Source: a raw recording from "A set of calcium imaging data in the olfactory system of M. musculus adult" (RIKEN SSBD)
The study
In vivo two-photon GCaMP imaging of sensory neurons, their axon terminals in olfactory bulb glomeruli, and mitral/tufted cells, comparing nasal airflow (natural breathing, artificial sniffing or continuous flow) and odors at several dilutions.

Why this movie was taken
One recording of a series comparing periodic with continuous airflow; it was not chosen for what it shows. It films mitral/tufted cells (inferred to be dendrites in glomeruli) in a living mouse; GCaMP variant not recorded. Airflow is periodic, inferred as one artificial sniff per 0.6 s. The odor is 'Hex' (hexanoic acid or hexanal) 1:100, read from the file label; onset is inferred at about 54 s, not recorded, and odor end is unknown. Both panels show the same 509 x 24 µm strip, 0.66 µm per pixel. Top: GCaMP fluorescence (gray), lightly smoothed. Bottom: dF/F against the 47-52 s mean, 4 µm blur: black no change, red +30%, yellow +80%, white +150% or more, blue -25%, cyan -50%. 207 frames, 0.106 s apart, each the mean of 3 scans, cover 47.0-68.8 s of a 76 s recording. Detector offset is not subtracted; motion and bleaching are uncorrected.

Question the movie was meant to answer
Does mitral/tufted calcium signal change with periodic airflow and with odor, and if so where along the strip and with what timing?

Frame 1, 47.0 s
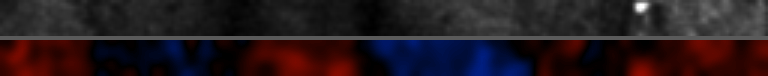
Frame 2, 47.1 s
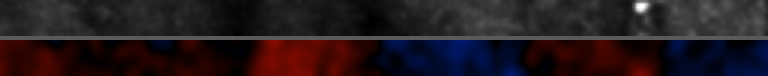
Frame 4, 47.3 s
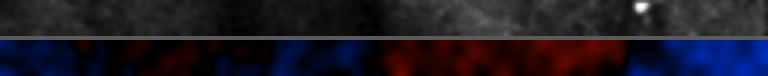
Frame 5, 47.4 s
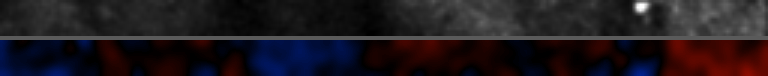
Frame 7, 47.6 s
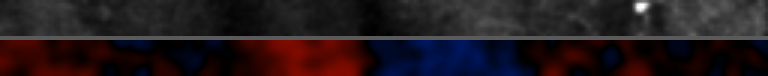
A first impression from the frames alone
A glomerulus's timing in the odorless sniff predicts whether odor excites or lowers it. Before odor, the right end, left-of-middle and left-end domains peak early in the sniff. The broad stretch and the domain beside the left end peak last. At odor, the early domains and the intermediate one rise, while the two late domains fall below their means. Mitral/tufted cells in late domains may be inhibited at each inhalation while early neighbors fire, so their late 'peak' may be release from inhibition that odor then deepens. On that view one network produces both the airflow delays and the odor sign. With six domains and one odor, coincidence is possible, and loss of airflow-driven glutamate input would also fit.

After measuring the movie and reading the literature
Late-in-sniff areas are lowered by one odor
In one strip of mouse olfactory bulb, the 2 of 6 glomerulus-like areas whose output-cell calcium peaks last in each odorless air pulse are the 2 that one odor turns down, but six areas and one odor cannot show that timing predicts the response, and a test of the proposed inhibition came out mostly against it.

What cannot be tested comes first: there is one strip, six domains, one odor, and no airflow, glutamate or drug data. The one available test of the proposed inhibition came out mostly against it.

What is seen: with odorless air pulsed every 0.6 s, mitral/tufted calcium in six neighboring domains (probably glomeruli) oscillates at fixed, different phases. The right end peaks first; left end, left-of-middle and intermediate follow 0.13-0.22 s later; the domain beside the left end (L2) and the broad stretch peak last, at 0.315 and 0.371 s. With odor, 4 of 4 earlier domains rise on average and 2 of 2 late domains fall by 8-9%. A second periodic trial repeats order and signs, but in the same domains. Averaging, blur, cropping and excerpting cannot produce this: phase plateaus have sharp borders, and bleed-through from earlier domains explains 0-18% of late-domain variance.

'Predicts' is too strong. Rank correlation is -0.83, two-sided p = 0.058. Chance is 1 in 15 if 'late' is fixed beforehand, 6 in 15 if only adjacency around the cycle is required.

The proposed cause is that early domains inhibit late ones at every sniff and odor deepens this. In favor, L2 is in antiphase to the right end and falls in the first odor frame. Against, L2's sniff modulation ignores the size of early activity: odor raises the left end's modulation about tenfold and the right end's 2.7-fold, while L2's stays 0.034-0.041. In continuous air with odor, early domains at the two ends pulse almost as strongly, but L2 modulates at only 0.018 and at another lag. The broad stretch is lowered only from the second sniff, and the earliest domain has troughs below baseline. Saturated inhibition or unimaged neighbors remain possible.

The continuous-air trial also limits the other idea. Without sniff locking, L2 falls by the same 8.4%, the broad stretch by 5%, so loss of pulsed airflow input cannot be the whole cause for L2. Loss of tonic drive remains open, and broad's modulation tends to shrink in odor.

Nearest opened paper: PMC7378796, where late baseline sniff phase and odor inhibition go together for single putative mitral versus tufted cells. What is left as new is a domain-level coincidence in one strip. Iwata et al. 2017, probably the source, was not readable and may contain it. Verdict: observation confirmed, prediction unproven, mechanism undecided and its simple phasic form disfavored.

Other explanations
1) Coincidence/no shared cause, about 60%. For: n = 6, one odor, one strip; chance 1/15, or 6/15 if phase zero is free; L2 and broad behave differently. Against: repeats, but in the same domains.
2) Shared lateral or feedforward inhibition, about 18%. For: L2 lies half a cycle (0.315 of 0.30 s) from the right end and falls in the first odor frame. Against: L2's modulation does not scale with early-domain activity, and changes amplitude and lag in continuous air; near-sinusoidal late waveforms, skew +0.05 and +0.22, not brief dips; no consistent negative residual coupling; broad falls one sniff late.
3) Reduced or late excitatory drive (receptor inhibition, less glutamate), about 20%. For: broad's sniff component also tends to shrink in odor (0.043 to 0.030; 0.042 to 0.020, intervals overlap); PMC8059884 finds suppressed MT glomeruli rarely show excitatory glutamate signals. Against loss of pulsed airflow input as L2's cause: L2's pulsed component survives in odor and the fall is equal without pulses.
4) Mitral/tufted weighting differing by domain: compatible with 1-3, not testable here; not given separate probability.
5) Artefact, about 2%. Bleed-through of earlier domains (non-negative mixing) explains 0-18% of late-domain variance; dark gaps do not fall in periodic trials and fall only about 0.01 in gap 1 of Hex_17.

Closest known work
Nearest opened: PMC7378796. Baseline sniff coupling classifies single cells as putative tufted (AP peak 150 ms) or mitral (269 ms); the early class shows more excitatory odor responses, the late class more and larger inhibition when awake. Same: baseline sniff phase goes with odor polarity. Left as new: only the domain-level coincidence, in one strip with one odor, and the continuous-air comparison.
PMC6597857 (opened): MT cells can be phasically suppressed by clean-air inhalation, one example the same in odor; polarity does not map clearly onto cell type. Differs: 0.25 Hz, no phase-polarity test in the passages read.
PMC8059884 (opened): suppressed MT glomeruli rarely show excitatory glutamate signals. Favors rival 3.
PMC12236928 (preprint, opened): output cells of glomeruli activated late by an odor are mostly inhibited early in odor. Differs: latency to odor, not odorless air.
PMC5179112 (opened): respiration itself drives excitation and inhibition gating MTC responses.
PMC13116878 (opened): airflow contributes to basal glomerular activity, which permits odor-evoked decreases.
Economo 2016 and Fukunaga 2012/2014 were seen only as citations, not opened.

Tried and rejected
Display: decoded color and linearised gray panels agree on phase. Three-scan averaging gives 5.6 samples per sniff; it smooths waveforms (so true brief dips could be rounded, weakening the sinusoid argument) but affects all domains alike and cannot create 0.13-0.37 s differences. The 4 µm blur, cropping to a strip and excerpting 47-68.8 s cannot produce plateaus about 60 µm wide or opposite signs; non-negative bleed-through explains 0-18% of late-domain variance. Clipping at +1.5 affects left-end size, amplitude and in-odor lag only.
Residual (non-sniff) correlations of L2 with earlier domains: -0.10 to +0.23, and +0.40 with intermediate in the main movie; no consistent antagonism. Broad against left-of-middle: -0.16, -0.41, -0.11. The -0.41 is the one value pointing to antagonism, and is not matched elsewhere.
Tonic brightness, periodic versus continuous: L2 about +2%, broad about +8%, but intermediate about +25%, so no conclusion.
In-odor lag of L2 moves about 0.04 s later in the main movie (intervals just separate), 0.02 s in Hex_19 (overlap); broad moves 0.11 s earlier in Hex_19 only. Inhalation-referenced phase, other odors and dilutions: not available.

